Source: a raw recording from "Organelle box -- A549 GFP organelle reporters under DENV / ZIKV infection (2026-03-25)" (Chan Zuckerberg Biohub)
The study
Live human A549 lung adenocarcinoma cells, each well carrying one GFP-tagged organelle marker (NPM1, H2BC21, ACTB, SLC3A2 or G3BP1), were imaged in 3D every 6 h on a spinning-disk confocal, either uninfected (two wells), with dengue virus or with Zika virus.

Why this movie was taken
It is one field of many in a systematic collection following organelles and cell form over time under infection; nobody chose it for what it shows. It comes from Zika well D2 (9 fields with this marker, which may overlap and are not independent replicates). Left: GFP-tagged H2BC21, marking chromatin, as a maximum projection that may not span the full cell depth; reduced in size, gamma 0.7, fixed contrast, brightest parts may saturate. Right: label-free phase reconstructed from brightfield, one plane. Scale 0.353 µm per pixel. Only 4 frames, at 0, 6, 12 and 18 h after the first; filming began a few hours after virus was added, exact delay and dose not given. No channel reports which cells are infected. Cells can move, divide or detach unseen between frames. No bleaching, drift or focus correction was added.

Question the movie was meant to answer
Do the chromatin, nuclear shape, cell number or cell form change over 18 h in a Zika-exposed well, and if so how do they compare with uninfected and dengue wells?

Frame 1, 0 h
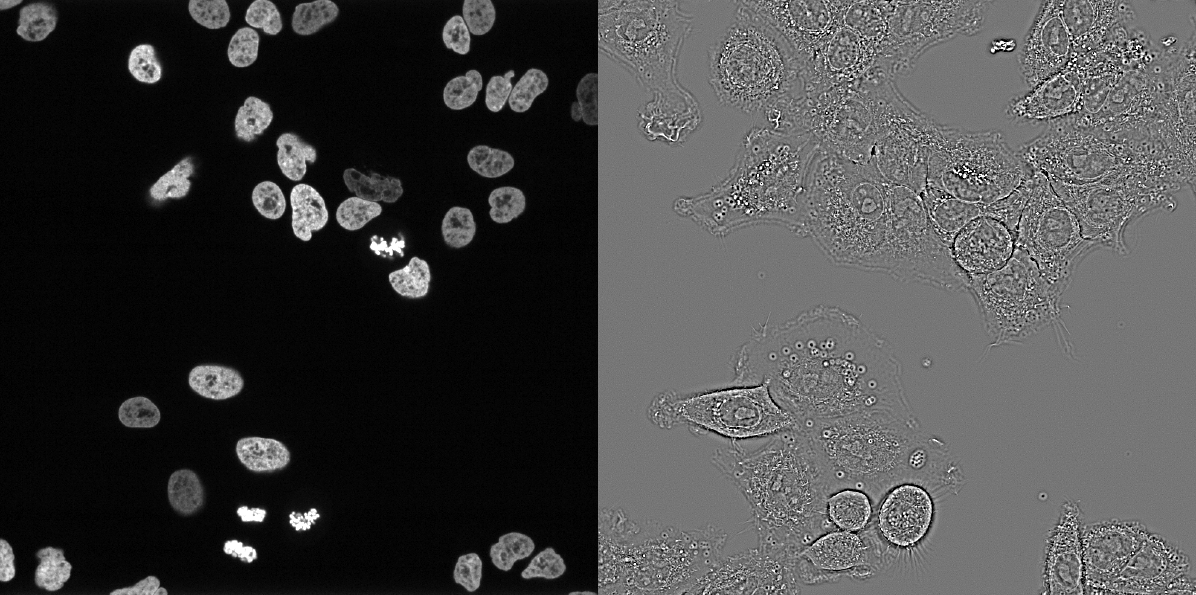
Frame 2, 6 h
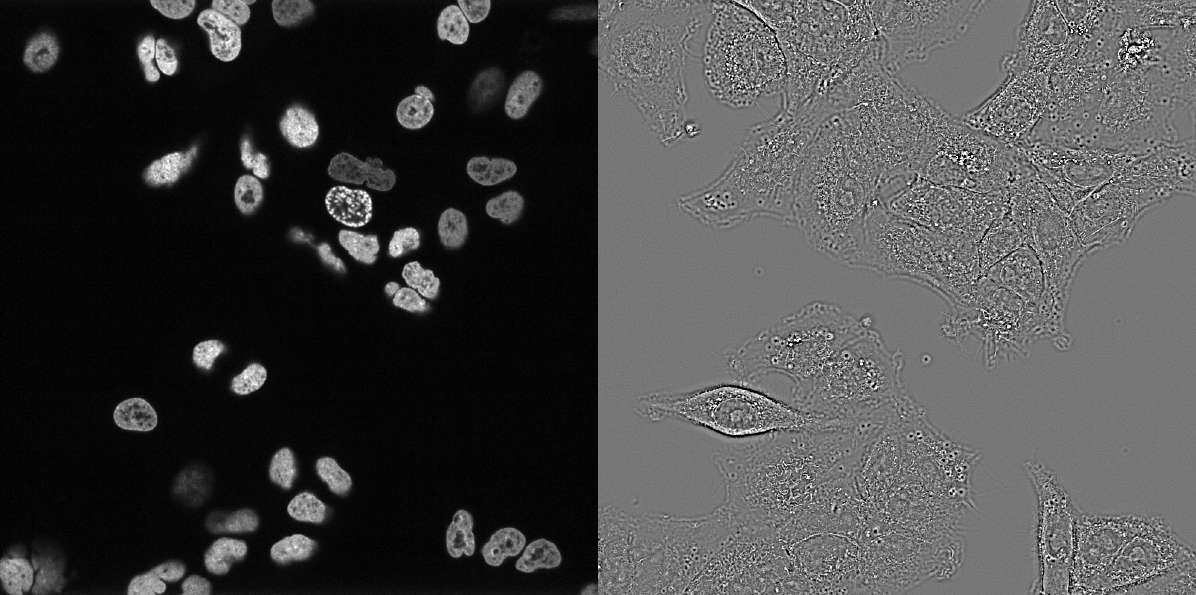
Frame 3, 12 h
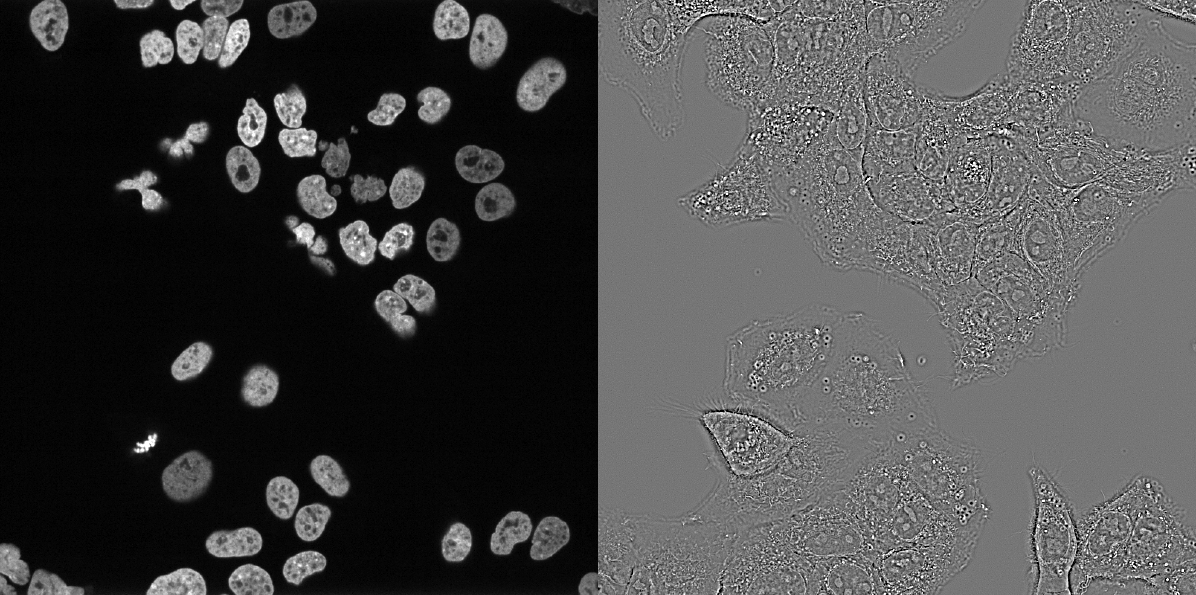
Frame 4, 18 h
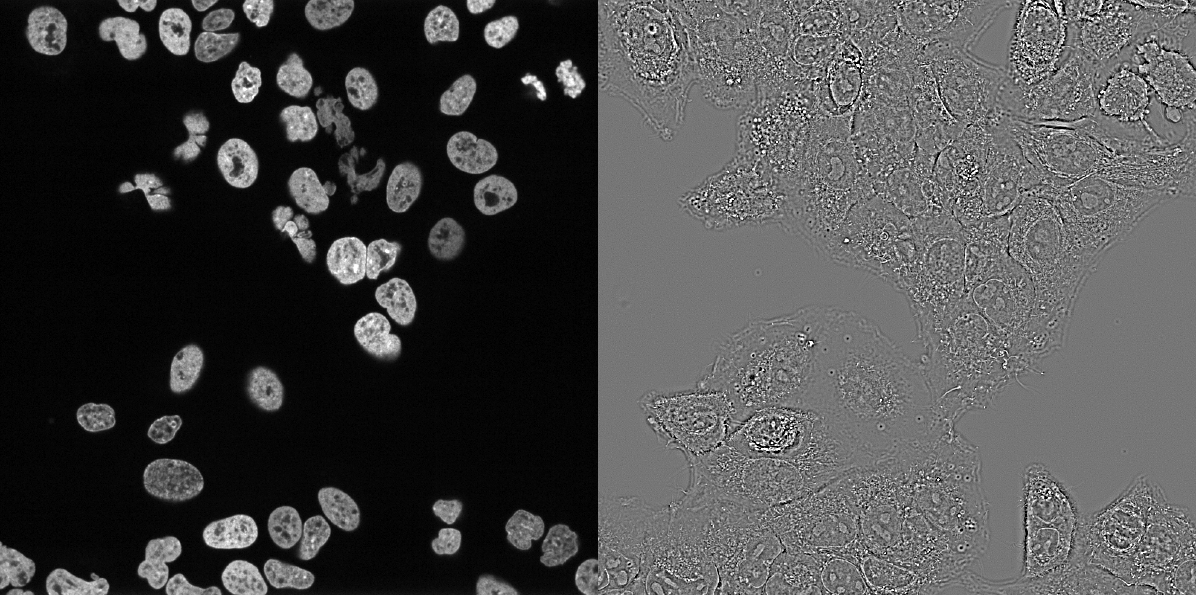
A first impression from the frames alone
Multilobed nuclei with narrow clefts that seem to converge on one side, stable for 6 h. Seen: three nuclei are split into several lobes at 12 h and keep the same general form at 18 h, when sharp focus shows thin dark slits between lobes, apparently meeting toward one side rather than lying at random. Known: clefts that converge on a point can come from microtubules or a compact body pulling or pressing at the centrosome, and Zika can gather ER beside a bent nucleus (PMC8699624). Failed segregation also gives lobes, but does not require a common focal point. Inference: a juxtanuclear organising centre may be carving these nuclei. The convergence is my reading of a projection, and infection is unmarked.

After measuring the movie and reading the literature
Lobed nuclei are ordinary; common cleft focus unproven
Three nuclei in this Zika-exposed field really are split into lobes at 12 and 18 h, but similar nuclei occur in an uninfected well, the gaps could not be shown to point at one organising centre, and what formed them was not seen.

The claimed meeting point of the clefts is unsupported. In none of six nucleus-images (three nuclei, two times) are cleft directions more one-sided than chance. Five of six give only one or two line-like slits, and two lines always meet; the one three-slit case misses a common point by 4.76 um. This is a weak negative: in synthetic nuclei with converging slits the detector found enough slits in only 6 of 40. By eye, two of three nuclei at 18 h do have slits opening to one side.

The lobes themselves are real in three of three nuclei at both times, with indentations up to 3.4-5.1 um deep. General form persists: each outline fits its own later outline (0.70-0.82) better than another's (0.58-0.66), although fine detail changes. The GFP is a maximum projection of possibly incomplete depth. It could turn overlapping lobes into apparent slits, hide bridges, or create the apparent one-sidedness; integrated intensity is not a strict DNA measure. It is less likely to invent the lobes, seen at two times, but cannot say whether they are joined.

Lobes are not peculiar to the Zika well. Nuclei with two or more deep indentations form 19/145 nucleus-images in three Zika fields, 9/86 in two uninfected fields and 6/69 in one dengue field (p=0.68, Zika against uninfected). With three or more, 11/145 against 3/86 (p=0.26), much of the gap being the index field. Counts are not independent and those uninfected examples come from one well, so a modest Zika excess remains possible.

The history suggests, without showing, a mitotic origin. One granule-packed cell with an unlobed nucleus at 0-6 h is followed by two such cells with lobed nuclei at 12 h, with a GFP ratio (1.38) like that of a neighbouring probable division (1.43). This is one case covering two nuclei; a cell moving in could mimic it, and the third nucleus has no secure parent. Against it, ten mitotic chromatin masses followed for 6 h gave no nucleus this deeply slit, though some were notched. An irregular mitosis must therefore be assumed, and I put this at about 45%.

Print already links lobed or invaginated nuclei to mitotic exit (PMC13672370; PMC4350100; PMC12669695), and Zika to a single bean-like nuclear concavity beside its compartment (PMC8699624). No paper accompanies the record. Nothing demonstrated here is new; z-stacks with tubulin, pericentrin and viral antigen would be needed to test an organising centre.

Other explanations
1. Interphase microtubule or centrosome carving (about 18%). For: 2 of 3 nuclei at 18 h have slits opening to one side; microtubules make invaginations elsewhere (PMC13672370). Against: 0 of 6 images one-sided beyond chance, no testable common point (weak test), lobes in uninfected cells. Needed and absent: tubulin, centrosome, z-stack.
2. Granules, vacuoles or crowding at the island edge denting nuclei (about 17%). For: concave sides face granules in phase. Against: the margin cell is much less granular; the granular cell at 0-6 h has an unlobed nucleus.
3. Zika replication compartment pressing on the nucleus (about 10%). For: toroidal compartment in most infected cells at 24 h with bean-like nuclei (PMC8699624). Against: one smooth concavity there, several clefts here; cell already granular at 0 h; no significant excess over uninfected; infection unmarked.
4. Overlap in projection, or early apoptosis (about 10%). For: a bright overlapped lobe in the margin cluster at 18 h. Against: GFP of the granular pair steady for 6 h, cells stay spread, no condensation.

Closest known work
PMC13672370 (nearest; opened at passages): mitotic slippage gives soft tetraploid nuclei whose invaginations hold microtubule bundles; nocodazole reduces them. Same: deep clefts after mitotic exit. Differs: induced, RPE-1, no virus; here two cells follow.
PMC8699624 (opened at passages): Zika and dengue form a toroidal juxtanuclear compartment with microtubules and centrosome, nucleus bean-like. Differs: single concavity, infected cells identified.
PMC4350100 (opened at passages): YB-1 loss gives lobulated nuclei through stray telophase microtubules; notes lobulated nuclei in some cancer cells. Differs: knockdown, HeLa.
PMC12669695 (opened at passages): without Aurora A activity chromosomes bend round NuMA-rich poles and new nuclei are misshapen. Differs: drug/depletion, HeLa.
PMC5303270 (opened, searched terms without match; abstract): Zika gives extra centriolar foci and spindle mispositioning.
PMC5180086 (abstract only): Zika and mitosis abnormalities in neural progenitors.
PMC13517270 (opened, only a reference matched): Zika NS3 compartment.
Left as new: nothing demonstrated; only the unproven one-sided cleft geometry.

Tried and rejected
Cleft-mouth resultant and slit-line convergence against random nulls: no support; synthetic controls show the slit detector is insensitive (6 of 40), and it also picked neighbours' edges and chromatin texture. Zika enrichment: not significant. Whole-field refocus at 18 h: no. First overlap test had failed controls; rerun with object masks. Ordinary mitoses as the usual source of such lobes: 10 masses followed, none target-like; counts against my reading, though the ten were found only by saturation and daughters were matched by place. Parent of the margin cluster: not secure.

